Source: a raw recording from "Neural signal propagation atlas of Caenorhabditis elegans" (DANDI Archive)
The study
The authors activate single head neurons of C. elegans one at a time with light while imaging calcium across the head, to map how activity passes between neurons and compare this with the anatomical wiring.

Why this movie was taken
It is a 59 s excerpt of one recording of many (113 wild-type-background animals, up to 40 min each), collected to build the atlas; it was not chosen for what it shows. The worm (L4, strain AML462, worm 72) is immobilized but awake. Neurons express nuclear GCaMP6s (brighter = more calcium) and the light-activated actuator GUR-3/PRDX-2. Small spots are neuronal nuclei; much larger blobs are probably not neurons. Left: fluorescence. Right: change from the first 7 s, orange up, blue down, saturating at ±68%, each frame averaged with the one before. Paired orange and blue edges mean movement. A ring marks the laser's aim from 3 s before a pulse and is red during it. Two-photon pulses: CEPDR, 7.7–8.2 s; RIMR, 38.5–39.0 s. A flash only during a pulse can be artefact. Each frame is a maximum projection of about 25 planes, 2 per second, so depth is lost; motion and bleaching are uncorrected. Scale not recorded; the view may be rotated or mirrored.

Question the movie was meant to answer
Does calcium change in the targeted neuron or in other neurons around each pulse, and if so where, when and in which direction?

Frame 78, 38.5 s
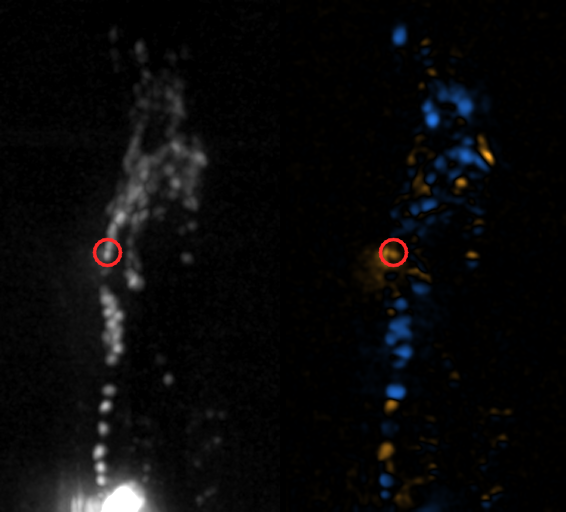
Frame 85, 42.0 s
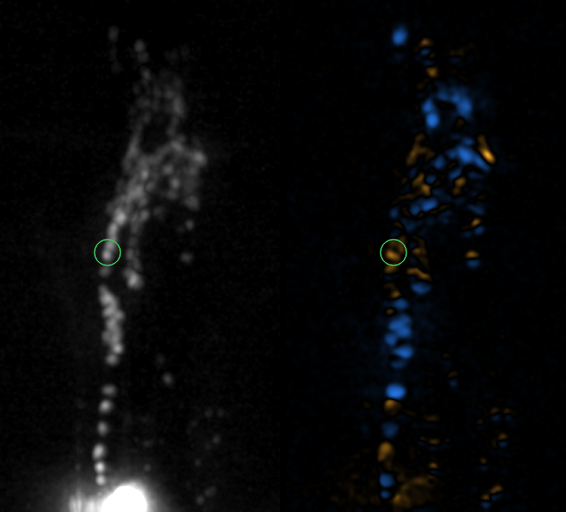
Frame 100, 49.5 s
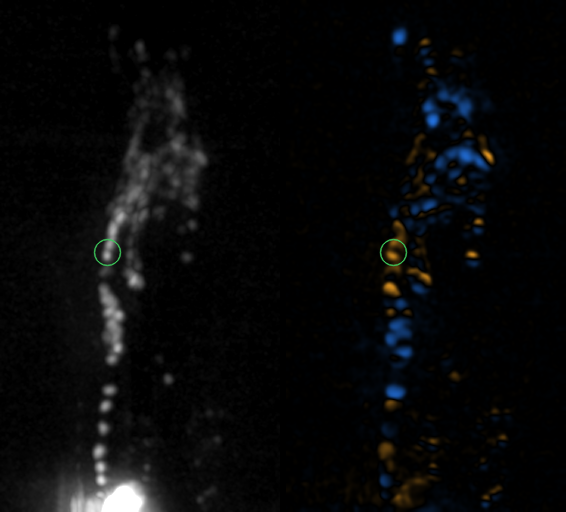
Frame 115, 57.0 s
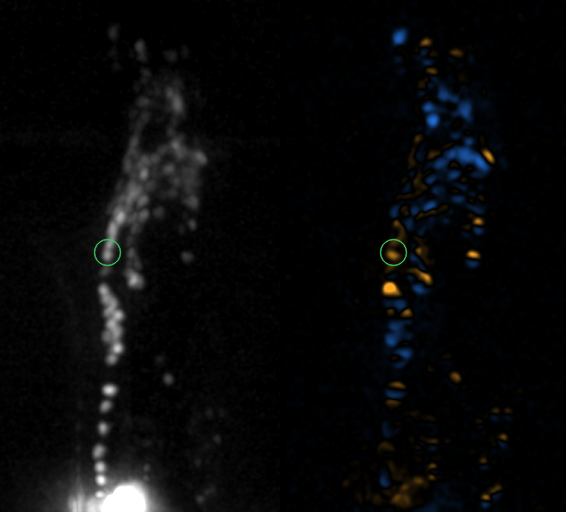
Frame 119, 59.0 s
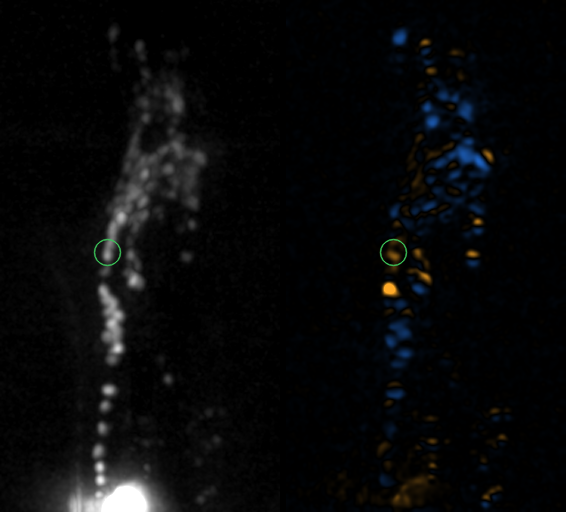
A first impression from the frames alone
One neuron ramps, then steps to a held plateau about 13 s after RIMR's pulse. Seen: a moderate gain at 45.5-50.5 s, then an abrupt rise to the display limit by 52-53.5 s, held to the last frame. It is the strongest compact gain late in the movie, with no equal dim edge. The ramp followed by a step looks like a cell crossing a threshold into an up state. The step falls in the same second as a tissue twitch at 52 s, but the twitch reverses and the plateau does not. Inference: bistability, mechanosensory or proprioceptive triggering by the twitch, slow transmitter action after RIMR's pulse, or spontaneous activity.

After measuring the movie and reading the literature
One nerve cell slowly brightens, no clear jump
One nerve cell in a worm's head doubled its calcium signal over about ten seconds and stayed high, as nine others of 48 also rose; the reported sudden jump is mostly a sampling and display effect, and the cause of the rise is untested.

Cause first: it is untested. There is one cell and one RIMR pulse, with no repeat, no sham, no cell names and no depth planes.

What is seen is a real-looking gain. A nucleus at the front of the retrovesicular cluster is steady for 40 s, begins to climb near 44 s, is clearly above baseline by 46 s and levels off near 54 s at a little over twice its starting value, declining only slightly. Fitted beside its neighbours, its centre moves by under a pixel and the neighbour does not brighten.

Could the processing have made it? The maximum projection hides depth, so slow axial drift is not excluded; nor is it favoured, since both frame parities agree and local background is flat. Projection and display did shape the 'step': the jump falls on a frame in which other nuclei drop sharply, the change panel averages pairs of frames and it saturates at +68%. A ten-second ramp fits much better than a step. Against my reading, adding a small step at 51-52.5 s gives +7.3±2.3 counts after correction (13.0±3.4 before), about 15% of the rise, with no gain in BIC. The reported twitch is at most 0.2 pixel, though the right-hand cells do make two of their larger, tiny steps then. The excerpt ends at 59 s, so the plateau's length is unknown.

The cell was not alone: 10 of 48 nuclei away from the rings rose by more than 20% between 40-44 s and 53-59 s, and 4 fell. Eight of the ten risers had been brighter at the start, and all four fallers dimmer, so most were returning toward the initial state. The focal cell had not been bright before. Correlations looked strong, but mismatched windows give similar values, so I do not rely on them.

RIMR's spot shows no response beyond sham windows, and the focal cell is flat for four seconds after the pulse. Across six movies, 31 off-target rises were counted: 5 before any pulse, 9 more than nine seconds after the latest one, and 4 in the 4-9 s range where this event lies, against 6.1 expected. However, 13 fell within four seconds of a pulse (5.0 expected, p=0.001), and the post-RIMR window has the most risers of any in this movie. A slow or network-level effect of the pulse therefore stays open at about 22%.

The source paper says single traces can pass for responses and fail its tests, and that responses vary by trial; it also reports very little spontaneous activity at this light level, which counts against my reading. An ordinary slow state shift remains the best explanation, at about 65%.

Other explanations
Slow effect of RIMR's pulse (tyramine, peptide, polysynaptic, or tipping the network state): 22%. For: follows the pulse; most nuclei ever rising in one window did so then; no ramp followed CEPDR's pulse in this cell. Against: no RIMR autoresponse, 1 event, onset later than the pulse-enriched 0-4 s.
Axial drift or reshaping bringing a brighter nucleus into depth range: 9%. For: projection hides depth, no reference channel, slight widening. Against: stable centre, non-brightening fitted neighbour, flat background, both frame parities.
Cell-intrinsic bistable jump: 3%. For: held level, possible ~15% sub-step. Against: most of the gain is a ~10 s ramp; nuclear calcium cannot show membrane bistability.
Twitch as trigger: 1%. No twitch above 0.2 px; the ramp began about 8 s earlier.

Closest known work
Nearest: PMC10632145 (opened, passages): same dataset, reports isolated and variable post-stimulus transients and slow population oscillations. What is left as new is only this one unnamed cell's trace. 
PMC6624016 (opened, passages): models recordings from immobilized worms as looping command states; similar slow collective dynamics; differs in having named cells and no single-cell stimulation. 
PMC8570696 (opened, passages): RIM stabilizes motor states, and silencing RIM reduces AVA's low-to-high transitions in immobilized worms; a plausible route for a RIM effect, but in AVA, by silencing, not a slow ramp in this cell. 
PMC13661047 (opened, passages): clusters of co-active motor/command neurons; no match found for this cell.

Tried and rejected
Pure step: loses to ramp, raw and corrected; small added step not excluded. Twitch: none above ~0.2 px, while the change index detects both laser pulses. In-plane neighbour bleed and odd/even sweep artefact as sources of the whole rise. RIMR autoresponse: none against sham windows. Correlation as evidence of a shared shift: dropped after the mismatched-window control. Cell identity: not assignable. First script failed on a missing module.

